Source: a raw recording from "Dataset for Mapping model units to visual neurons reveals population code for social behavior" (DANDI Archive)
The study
The authors ask how the lobula columnar (LC) visual neuron types of male Drosophila carry the sight of a female from optic lobe to central brain and guide courtship. They combine behaviour with silenced LC types, a neural network model and calcium imaging.

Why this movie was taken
It is one of many recordings made to measure visual responses in five LC types (LC6, LC11, LC12, LC15, LC17). A 4-7-day-old male is head-fixed on an air-supported ball; a screen on his right shows moving spots and an animated female changing size, position and rotation. The optic glomerulus (massed axon terminals of one LC type, not named in the file) is imaged in the right hemisphere by single-plane two-photon microscopy of GCaMP6f, brighter when calcium rises. Left: fluorescence. Right: smoothed rise above each pixel's 25th percentile in this clip. The excerpt has 200 frames, about 0.3 s apart (0-59.7 s), each averaging 15 raw frames. Sideways motion was corrected (up to 24 raw px); depth motion and bleaching were not. Stimulus times and scale are not recorded; orientation may be rotated or mirrored. The clip was not chosen for its content and may be uneventful.

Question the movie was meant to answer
Does calcium in these LC terminals change during the visual session, and if so when, where and how strongly?

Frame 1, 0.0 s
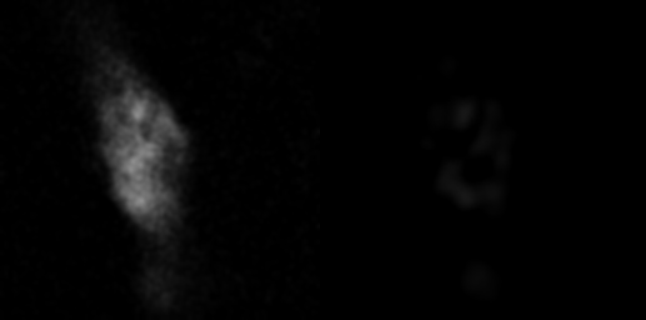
The terminals of one LC type are near their resting calcium level as the clip opens. Each LC neuron spreads dendrites over a small patch of the lobula, where it pools motion and contrast signals from upstream visual cells, and sends an axon to the central brain. There the axons of the whole population converge into one optic glomerulus and synapse onto downstream neurons. In other work, much of the retinotopic map is lost in this convergence, so the summed glomerular signal says more about what was seen than where. When terminals depolarise, calcium enters through voltage-gated channels, drives transmitter release and brightens GCaMP6f. The experiment asks whether spots or a moving fictive female evoke such entry.

The terminals pack into a dense, spindle-shaped neuropil that thins into a faint strand at each end; one strand is probably the incoming axon bundle, though this plane cannot show which. Fine mottling and small dim gaps suggest clustered boutons among unlabelled partner processes or glia. This resting glow reflects indicator amount and terminal density as well as calcium, so it does not by itself mean activity. The rise map holds only weak, scattered patches, compatible with slight spontaneous activity or noise, and no glomerulus-wide response is under way.

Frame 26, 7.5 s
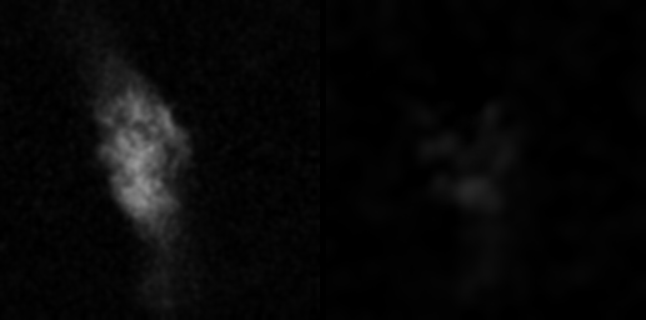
The terminals stay close to resting calcium, with no population-wide response in these 7.5 s. The glomerulus keeps almost the same brightness and mottled texture. A weak rise keeps returning in its lower half, along one flank and in the lower strand. It is strongest near 3.6 s, fades by about 6.3 s and is patchy again at 7.5 s. A small subset of LC axons may be depolarising slightly, but I would not call this an evoked response, because the whole glomerulus changes by only a few per cent. Slight depth movement, bringing different boutons into the plane, could produce the same edge-hugging pattern.

The tissue around the glomerulus gives a clue to the stimulus. The whole field brightens evenly at 0.6 s, dims between 4.5 and 6.3 s and brightens again at 6.6 s. GCaMP6f confined to one glomerulus could not do this; stray light from the fly's screen probably does, since a visual display can bleed into two-photon detectors (PMC7515906). The terminals respond clearly to neither step, so their quiet is probably not due to an unchanging screen.

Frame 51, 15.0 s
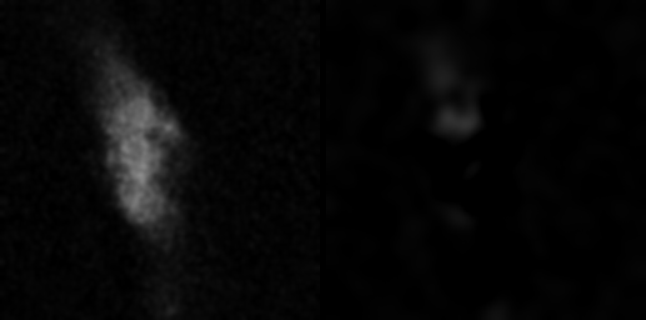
A group of LC terminals in the lower half probably takes up calcium briefly, after which the brain shifts in depth and no population-wide response follows. From 7.8 to 8.4 s the weak lower-half rise strengthens into an oblique streak, and the glomerulus reaches about 12% above rest at 8.1 s while the upper third does not rise. The brain jolts sideways at 8.1 s, but the streak is already there at 7.8 s, which favours calcium entry. It is much weaker by 8.7 s and gone by 9.9 s.

A patch in the upper third and the strand above it appears at 10.5-10.8 s, vanishes, and returns from about 12.6 s to be strongest at 14.4-15.0 s. Each time the glomerulus narrows, the lower strand dims and the bouton mottling is replaced by a different pattern. Calcium entry would brighten existing boutons in place, not redraw outline and texture together, so the plane is probably cutting another slice. In other flies too, brain motion changes how much of a glomerulus is imaged (PMC9651947).

The whole field dims at 10.5-12.3 s, probably because the screen darkens, and the terminals stay at rest throughout.

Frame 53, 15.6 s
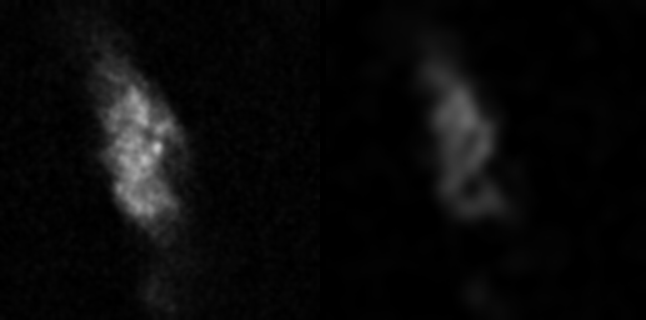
The LC terminals now show their first glomerulus-wide rise, probably real calcium entry across many axons. At 15.0 s the rise was confined mainly to the upper third. By 15.3 s it runs down the core to the lower end, and by 15.6 s it fills most of the glomerulus, still strongest in the upper third, while the surrounding tissue stays dark. This steep build-up over about 0.6 s suits GCaMP6f following depolarisation of many terminals. A stimulus that drives many dendritic fields could do this, as could shared spontaneous input.

Some boutons brighten more than their neighbours, and one dim pocket in the lower part barely rises, so participation looks uneven. Movement contributes too: the mottling sharpens again and the lower strand shifts sideways, so the plane is probably still moving and the size of the rise is uncertain. The upper patch I put down mainly to a depth shift may partly have been the start of this response.

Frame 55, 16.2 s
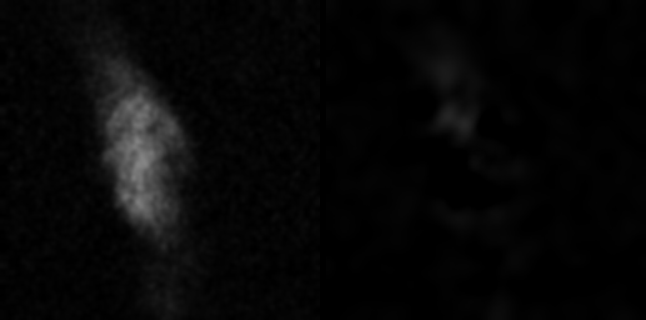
The glomerulus-wide rise ends almost as fast as it began, so if the LC axons depolarised together, they did so only briefly. From 15.6 to 15.9 s the outline and much of the bouton mottling are retained while the rise falls from about 27% to 12% above rest and breaks into patches. Dimming of largely the same boutons suits calcium being pumped out and buffered once input stops, and GCaMP6f can fall within a few tenths of a second.

The next step is less clearly physiological. By 16.2 s the brightest boutons have gone, the texture is smoother and the outline is a fuller oval, so the plane has probably shifted in depth again. Only a weak patch remains in the upper third and toward the upper strand, perhaps a few axons still active or a different slice. Movement probably shaped where the rise looked strongest, but the depths shown before it differ by only a few per cent in the mean brightness of the glomerulus. That is too little to produce the whole rise, so calcium entry remains its likelier main cause. Neither a visual nor a spontaneous trigger can be established.

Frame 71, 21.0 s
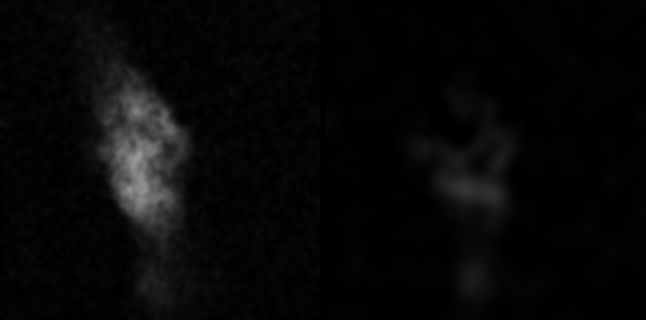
The LC terminals return to a weak, uneven signal with no second population-wide response, and the plane probably shifts back toward its earlier depth. From 16.2 to 19.5 s the upper-third patch waxes and wanes around the same place, dipping near 17.7 s. By 20.1 s it has nearly gone, and a band across the lower half, one flank and the lower strand have risen instead, slightly stronger by 21.0 s.

Separate groups of axons could have swapped activity, for example if a stimulus crossed different dendritic fields. But calcium would not move the lower strand sideways, sharpen the flank and bring back coarse mottling with dim gaps, all of which accompany the swap. The new pattern also resembles the weak lower-half rise of the first 9 s, so the brain probably alternates between two positions, each exposing different terminals. This favours movement over lingering activity for the upper patch, though a small local calcium change remains possible.

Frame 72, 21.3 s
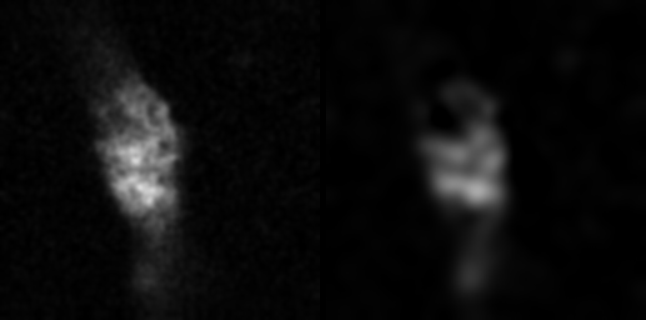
Many LC terminals now probably take up calcium together in a second, stronger rise, this time centred on the lower two-thirds of the glomerulus. Within 0.3 s the weak band across the lower half becomes the brightest part of the rise map, and the middle and one flank join it. The upper third, which led the rise at 15.6 s, lifts only slightly and keeps a pocket with no rise. The lower strand brightens modestly, while the surrounding tissue stays almost dark.

Such a jump is fast but possible for GCaMP6f if many axons depolarise at once. The uneven pattern could mean that different axons are recruited than before, or that the plane cuts different terminals. Movement contributes again: the outline becomes shorter and narrower and the mottling sharpens, although active boutons standing out from quieter neighbours would also sharpen it. The lower band I put down to movement at 21.0 s may partly have been the onset of this rise. Its trigger remains unknown.

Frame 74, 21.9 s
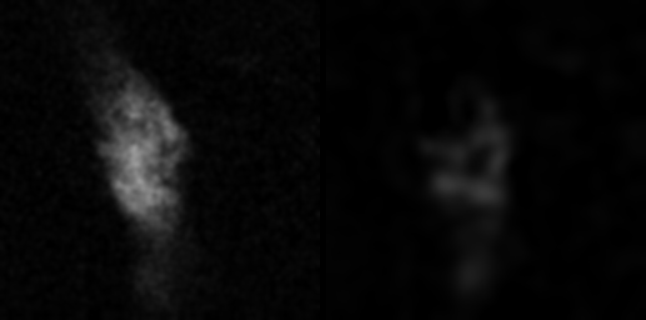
The LC terminals lose most of the second rise within 0.6 s, probably because shared input stopped and calcium was pumped out and buffered. The fall is stepwise but keeps its layout: at 21.6 s the middle, one flank and lower band are still raised but dimmer, and by 21.9 s only a faint remnant of the band and flank is left, much like the weak pattern at 21.0 s. Dimming in place with the bouton mottling largely kept at 21.6 s is what calcium clearance would produce, and the speed is plausible for GCaMP6f.

The brain is probably still moving too: the glomerulus lengthens toward the upper strand again and its texture softens by 21.9 s. Some of the loss may therefore be terminals leaving the plane. Like the rise at 15.6 s, this one is brief and coincides with movement, so a twitch of the fly could underlie both. A visual trigger remains unproven.

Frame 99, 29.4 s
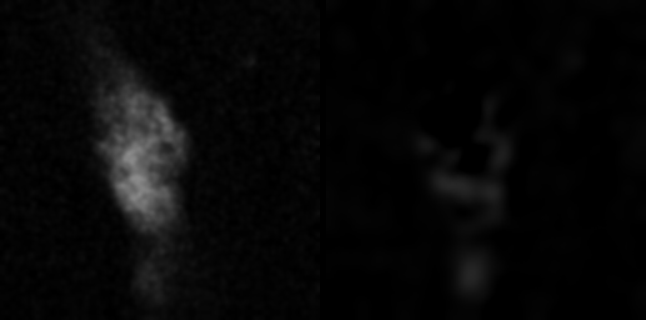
Some LC terminals probably take up a little calcium at 25.5-26.7 s, but no strong third rise occurs in these 7.5 s. The whole field dims gradually from 22.5 s and brightens again by 24.6 s, probably because the screen darkens and recovers. The terminals sit at rest through the dimming. About a second after the light returns, a loop brightens around the glomerulus, reaching the upper third, and the mean climbs about 13% above rest. By 25.8 s the loop becomes an oblique streak along one flank of the lower half. The rise exceeds the few per cent expected from a change of depth, and the brain hardly shifts sideways at its onset, so calcium entry is the better reading. A shift at 26.7 s ends this clear view. The link to the returning light is a guess.

Afterwards the band across the lower half, the flank and the lower strand keep nearly the same layout to 29.4 s. GCaMP6f normally decays within about a second of a brief calcium rise, so this pattern is not the tail of the event at 21.3 s. I was therefore probably wrong to call it a remnant at 21.9 s. It more likely reflects which terminals lie in this plane, though weak tonic activity in a few axons remains possible.

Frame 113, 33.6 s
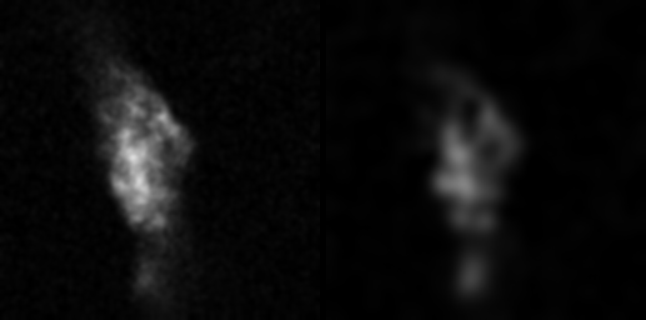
Many LC terminals probably take up calcium together in a third rise, after a lull in which the plane appears to shift. The weak lower-half band strengthens briefly at 30.0 s, then almost vanishes by 30.9 s as the glomerulus lengthens, its texture softens and the lower strand dims. That joint change favours depth movement over tonic activity in a few axons.

The terminals then stay quiet until a faint, patchy rise appears at 33.0 s and strengthens sharply by 33.6 s. It is strongest in the middle and lower half, with weaker rises along the opposite flank and in the lower strand, while much of the upper third rises little. The layout resembles the 21.3 s rise more than the upper-led one at 15.6 s, so similar axons may be recruited again. The outline changes only modestly from 33.0 s, which supports calcium entry, but sharper mottling and a narrower lower strand suggest that movement still contributes. A visual trigger cannot be established.

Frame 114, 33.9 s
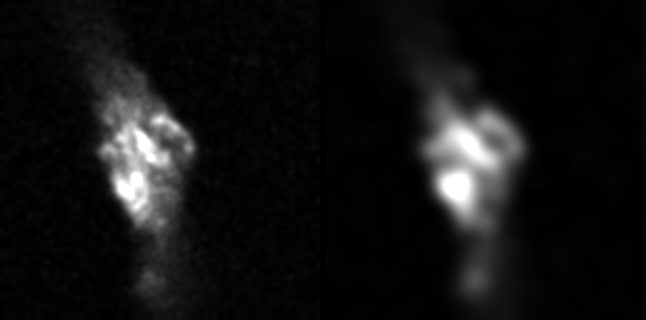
The third rise becomes the strongest so far, and calcium entry into a subset of LC terminals is now its most likely main cause. Within 0.3 s, one cluster on the lower flank and an oblique band through the middle brighten steeply, enough to saturate the rise map, so their true peak cannot be read. The opposite flank brightens as a loop around a dim pocket already present at 33.6 s, while the upper third and both strands rise much less.

Depth movement alone would hardly produce such intense clusters within a largely preserved outline, though sharper texture and slight displacement show that it still contributes. The unevenness refines my 33.6 s reading: many terminals rise, but a few groups dominate. Probably some axons are driven harder, as when a stimulus covers only some dendritic fields, or local inhibition restrains other terminals. Dim pockets may hold quiet boutons or unlabelled processes. The trigger, visual or otherwise, remains unknown.

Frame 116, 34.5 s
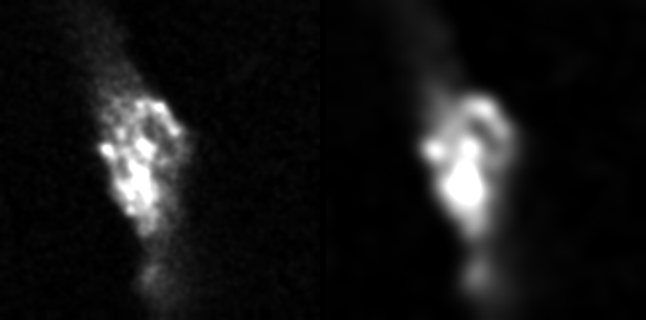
Several groups of LC terminals keep their calcium high, and the strongest group enlarges. This makes the third rise more sustained than the first two, which were fading within 0.3 s of their strongest frames. The glomerulus peaks at 34.5 s at a little over twice its resting brightness, a minimum because the brightest boutons saturate. The lower cluster spreads toward the core by 34.2 s and joins the mid-core spot by 34.5 s. A compact spot on the same flank, weak at 33.9 s, stands out by 34.2 s and persists, while the top of the loop on the opposite flank brightens mostly by 34.5 s. The lower strand brightens by about a third at 34.5 s and the upper strand gains little.

Continued input, perhaps recruiting more axons, would hold calcium up against clearance like this. Staggered brightening could come from a stimulus crossing different dendritic fields, but this is a guess. The oblique band also shrinks to a spot, the lower part of the opposite flank dims and the outline narrows slightly, so the plane is probably still shifting. Some apparent recruitment may therefore be different boutons entering view, though movement alone poorly explains such bright, persistent clusters.

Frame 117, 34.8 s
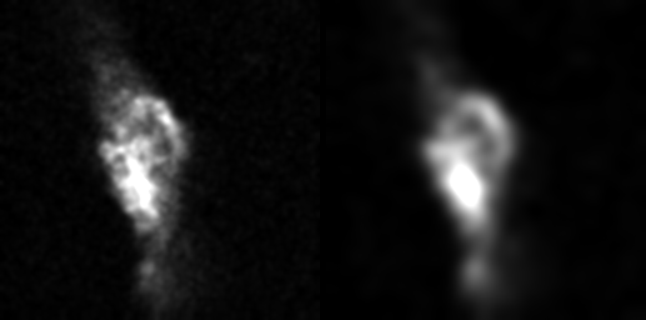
The LC terminals probably begin to lose calcium from the third rise, as clearance overtakes entry in most groups while the strongest group still holds high. The lower cluster remains saturated in the rise map, but its saturated area shrinks and it loses its bright link to the mid-core spot. That spot and the compact flank spot fade into a weaker band joining flank to core, and the top of the loop dims without disappearing. The lower strand barely changes.

Weakening input to several axon groups would produce this, with the lower cluster either still driven or starting from a higher peak that saturation hides. The outline is largely kept, which favours calcium clearance. However, two discrete spots turning into a band within 0.3 s also suggests that slightly different boutons have entered the plane. The brief life of the mid-core spot makes the recruitment I suggested at 34.5 s less certain. One interval cannot show whether the decline will continue.

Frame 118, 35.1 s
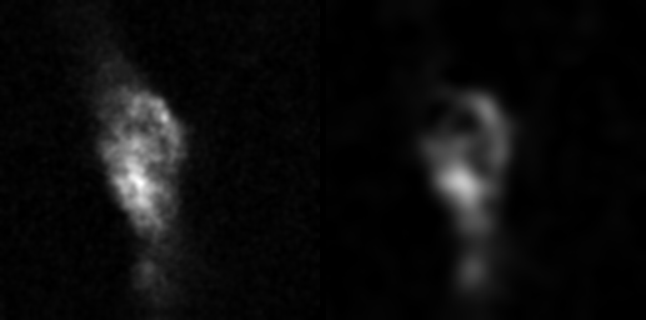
The LC terminals are now clearly losing calcium, which confirms that the third rise was ending at 34.8 s. The strongest cluster drops out of saturation within 0.3 s but remains the brightest group, in almost the same place. The flank-to-core band and the loop on the opposite flank fall to roughly half or less, while the upper third and upper strand return close to baseline.

This near-simultaneous fall across separate groups suggests that a shared input has weakened, leaving pumps and buffers to clear calcium. The cluster probably outlasts the others because it started higher, though some drive may continue. Keeping the same layout favours clearance, but the mottling also softens and the glomerulus looks fuller below, so a depth shift probably speeds the apparent fall. The lower strand loses about 40% of its rise in the same step. Having grown and now faded with the terminals, it probably carries processes of the same active LC axons, although scattered light from the bright cluster could add to it.

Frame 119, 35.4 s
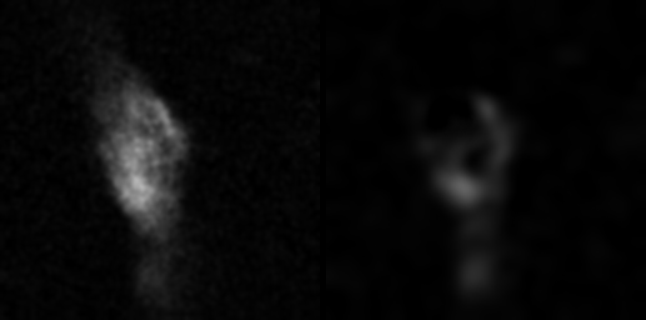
The LC terminals keep clearing calcium, and the third rise is now close to its end, about 2 s after its first clear frames. The lower cluster falls to roughly half its 35.1 s level while staying in place, and the loop on the opposite flank falls by a similar fraction. The flank-to-core band nearly disappears, and the upper third is back at baseline.

Similar fractional losses in the cluster and loop suggest that pumps and buffers are clearing calcium at a common rate after input has stopped. This makes continued drive to the cluster, which I left open at 35.1 s, less likely; it probably remains brightest because it started higher. The band's steeper loss fits less well. The glomerulus also fills out toward the upper strand and its mottling softens, so a depth shift probably removes some active boutons from view. The lower strand loses about another third of its rise, which again ties it to the response. What is left may partly reflect the plane's position, because a weak rise there accompanied the quiet lower-half pattern as well.

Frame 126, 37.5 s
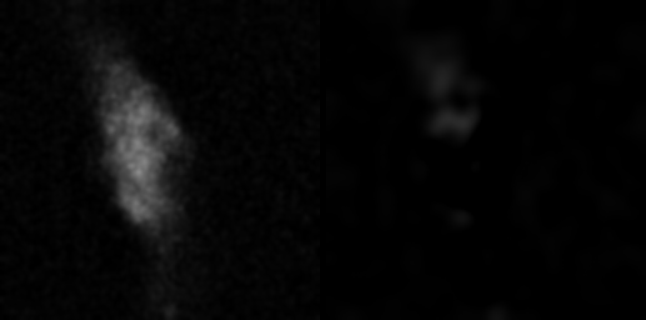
The LC terminals finish clearing calcium from the third rise by about 36.6 s, and the plane then probably shifts toward the glomerulus's other position. The lower cluster fades in place, modestly by 35.7 s and to a faint band by 36.0 s, consistent with pumps and buffers emptying terminals that no longer receive input. The loop on the opposite flank fades unevenly: its top nearly holds at 35.7 s while its lower limb dims. That weakens the common clearance rate I suggested at 35.4 s; lingering drive or movement may differ between groups.

From 37.2 s a weak patch appears in the upper third and strengthens by 37.5 s, as the glomerulus narrows, its far flank dims and the lower strand thins and shifts sideways. This repeats the change seen near 15.0 s, favouring newly exposed terminals over new calcium entry. However, a glomerulus-wide rise followed that earlier patch, so a starting response in upper axons remains possible.

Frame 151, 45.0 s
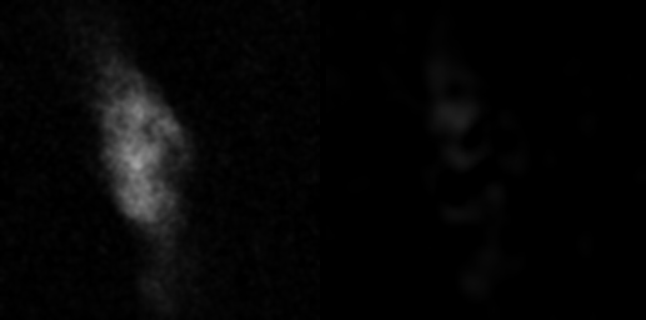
The brain probably makes its largest movement so far, and the LC terminals show no clear population-wide calcium response. From 37.8 s the bouton pattern becomes unrecognisable. The upper patch becomes a strong rise in the normally dim upper strand at 38.7 s, weakens at 39.3 s as the brain swings partly back, and returns at 39.9 s. At its extremes the glomerulus is a narrower, smoother band whose far flank and lower strand largely vanish, and its mean signal in the usual outline falls by up to 30%. Bright terminals moving into dim places would produce the upper rise without calcium entry; the separate bright piece at the top edge is only a mirror copy left by the motion correction.

By about 40.8 s the broader outline, coarse mottling and dim gaps have returned, and only weak, changing patches remain through 45.0 s. This repeated, reversible swing suggests a body movement or muscle contraction, though its cause is not visible. The 37.5 s patch was therefore probably the start of this shift rather than of a response.

From 44.4 s the whole field begins a partial dimming, probably of the screen, and by 45.0 s the terminals have not responded.

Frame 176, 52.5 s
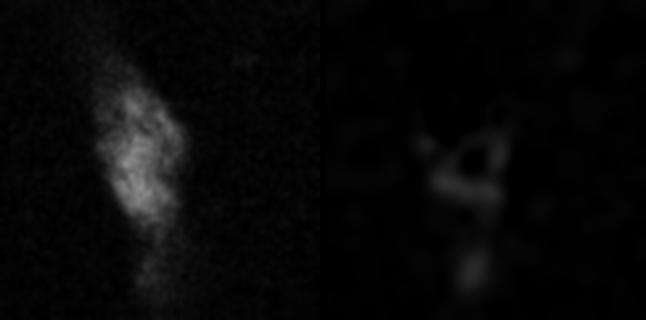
Many LC terminals probably take up calcium for a few tenths of a second at 48.0 s, the clearest event in a mostly quiet interval. The glomerulus rises about 18% above rest in that one frame. A sharp oblique streak and several bouton clusters stand out in the lower half, with a fainter rise in the upper third. By 48.3 s it is fading in place, and by 48.6 s only patches remain. The outline and mottling are largely kept and the brain barely shifts sideways, so calcium entry explains this better than movement.

A weaker rise at 46.2-46.5 s joins the lower half, one flank and the lower strand while part of the upper third stays at baseline. This layout recurs from the first 9 s and 21-30 s, so a return to the same depth probably explains much of it, perhaps with a small calcium entry added.

The whole field stays partly dim until 45.6 s and dims fully at about 50.1-51.6 s, probably as the screen darkens, yet the terminals change little during either dip. The lower-half band, weak during the second dip, strengthens by 52.5 s with the flank and lower strand, around a dim pocket.

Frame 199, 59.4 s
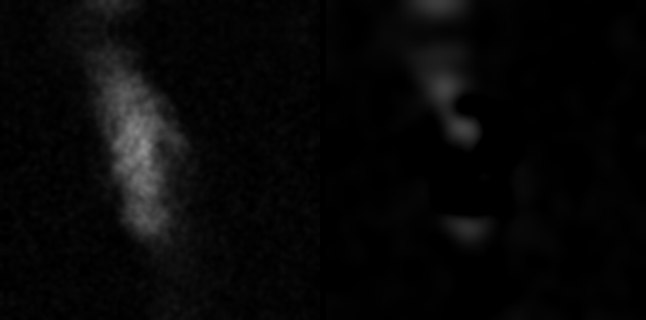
The LC terminals probably have a broad but modest calcium rise at 58.2-58.8 s, just before the brain swings to its most displaced position again. Earlier, at 52.8-53.1 s, an oblique streak in the lower half lifts the glomerulus about 10% above rest, perhaps a small calcium entry, and is mostly gone by 53.7 s. From 54.3 s a patch holds in the upper third as the outline narrows, the depth exchange already seen near 15 and 37 s, and it persists to 57.9 s.

At 58.2 s the rise spreads down the core to the lower end. At 58.5 s it peaks about 19% above rest, with discrete bouton clusters, a sharper mottling and a broader outline, and it is fading by 58.8 s. This resembles a weaker 15.6 s event. It lasts three frames and exceeds what the usual change of depth produces, so brief calcium entry across many axons is more likely than movement alone, though the brain is shifting by 58.8 s.

By 59.4 s the glomerulus is a smoother, narrower band, its far flank is dim, and the upper strand brightens as at 38.7 s; the piece at the top edge is again a mirror copy from motion correction. This favours recurrent movement over new activity. The sustained rise at 33.6-35.4 s remains the best evidence for calcium entry, its trigger unknown.

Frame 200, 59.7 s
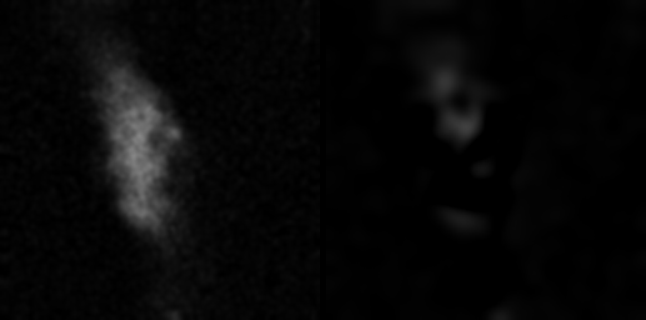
The brain is probably already moving back from its displaced position, and the LC terminals end the clip without a population-wide calcium response. Within 0.3 s the upper strand dims, and the glomerulus regains some width and coarse mottling. A compact spot, probably a bouton cluster, appears on the far flank beside a clearer dim gap. It looks brighter than at 59.4 s but barely registers in the rise map, so it more likely reflects terminals returning to view than calcium entry, although smoothing could dilute so small a spot. The weak rises left in the upper third and at the lower end shift and change shape, which also suits movement.

Over the whole minute, the terminals probably took up calcium in one strong rise at 33.6-35.4 s, dominated by a few groups, and in several briefer, weaker ones. Repeated depth shifts blur their sizes. None coincides with the dimmings of the whole field that probably mark a darkening screen, and without full stimulus times none can be called visual.

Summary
Each LC neuron samples a patch of visual space in the lobula and sends its axon into a shared optic glomerulus. Depolarised terminals there admit calcium, which drives transmitter release and brightens GCaMP6f. For most of the minute, these terminals stayed near resting calcium. Three rises stood out. Two were brief: about 27% above rest at 15.6 s and 39% at 21.3 s. The third appeared at 33.0 s, was dominated by a few terminal groups at 33.9-34.5 s, at least doubled the glomerulus's brightness and cleared by about 36.6 s. Its fading largely in place, as at 35.4 s, suits pumps and buffers removing calcium after input weakens. Weaker rises of 10-20% came at 8.1, 25.5-26.4, 48.0 and 58.5 s.

The brain also moved in depth, alternating between two usual positions and swinging furthest near 38.7-39.9 s and 59.4 s. Many weak patches, including those at 59.7 s, are better explained by this. The two usual positions change the mean by only about -4 to +8%, too little to produce the larger rises.

The whole field dimmed evenly at about 4.5-6.3, 10.5-12.3, 22.5-24.3, 44.4-45.6 (partly) and 49.8-51.6 s. Stray light from the fly's screen is the likely source, and the terminals showed no clear response during any of these dips.

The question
The movie answers when, where and how strongly calcium changed, but not which stimulus caused it. Calcium very probably rose at 33.6-35.4 s, most strongly in a lower-flank cluster and an oblique mid-core band, with a loop on the opposite flank, far above the level at 0.0 or 21.0 s. The rises at 15.6 and 21.3 s are probable: movement altered their shape but is unlikely to explain their size. Strength is a minimum for the third rise, which saturated, and bleaching was uncorrected. The three main rises came while the field was steadily lit. Weaker rises sometimes followed the light's return, but not more than chance timing would give. A small moving object would hardly change the total light, so a visual trigger stays possible.

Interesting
1. A few terminal groups dominated the third rise, beside dim pockets, and brightened in stages. The glomerulus may keep some spatial order: the LC6 glomerulus has a coarse one, and its neurons receive feedback from probably inhibitory glutamatergic cells (PMC7744102). The unevenness is clear; its cause is a guess. Volumetric imaging with a red reference, spots at mapped positions, and knockdown of GABA and glutamate-gated chloride receptors in LC neurons would separate these.

2. Some rises coincided with apparent movement. A motor signal could be involved, but in other work walking weakens the small-object responses of LC11, LC12 and LC15 and leaves LC6 and LC17 unchanged (PMC9651947), so direct drive by walking is not expected. Confidence is moderate for the coincidence and low for a neural link. Ball and proboscis tracking, with a calcium-insensitive marker, in darkness and during stimulation, would test this.

3. The terminals stayed quiet when the field darkened, whereas in three of five other recordings of this dataset similar dimming came with calcium rises of 40% or more. This LC type may ignore what darkened the screen, perhaps a large dark object, or the object may have missed the active dendrites. Confidence is high for the quiet and low for its cause. The recorded stimulus log, and looming and small-spot stimuli shown to an identified LC type, would tell.

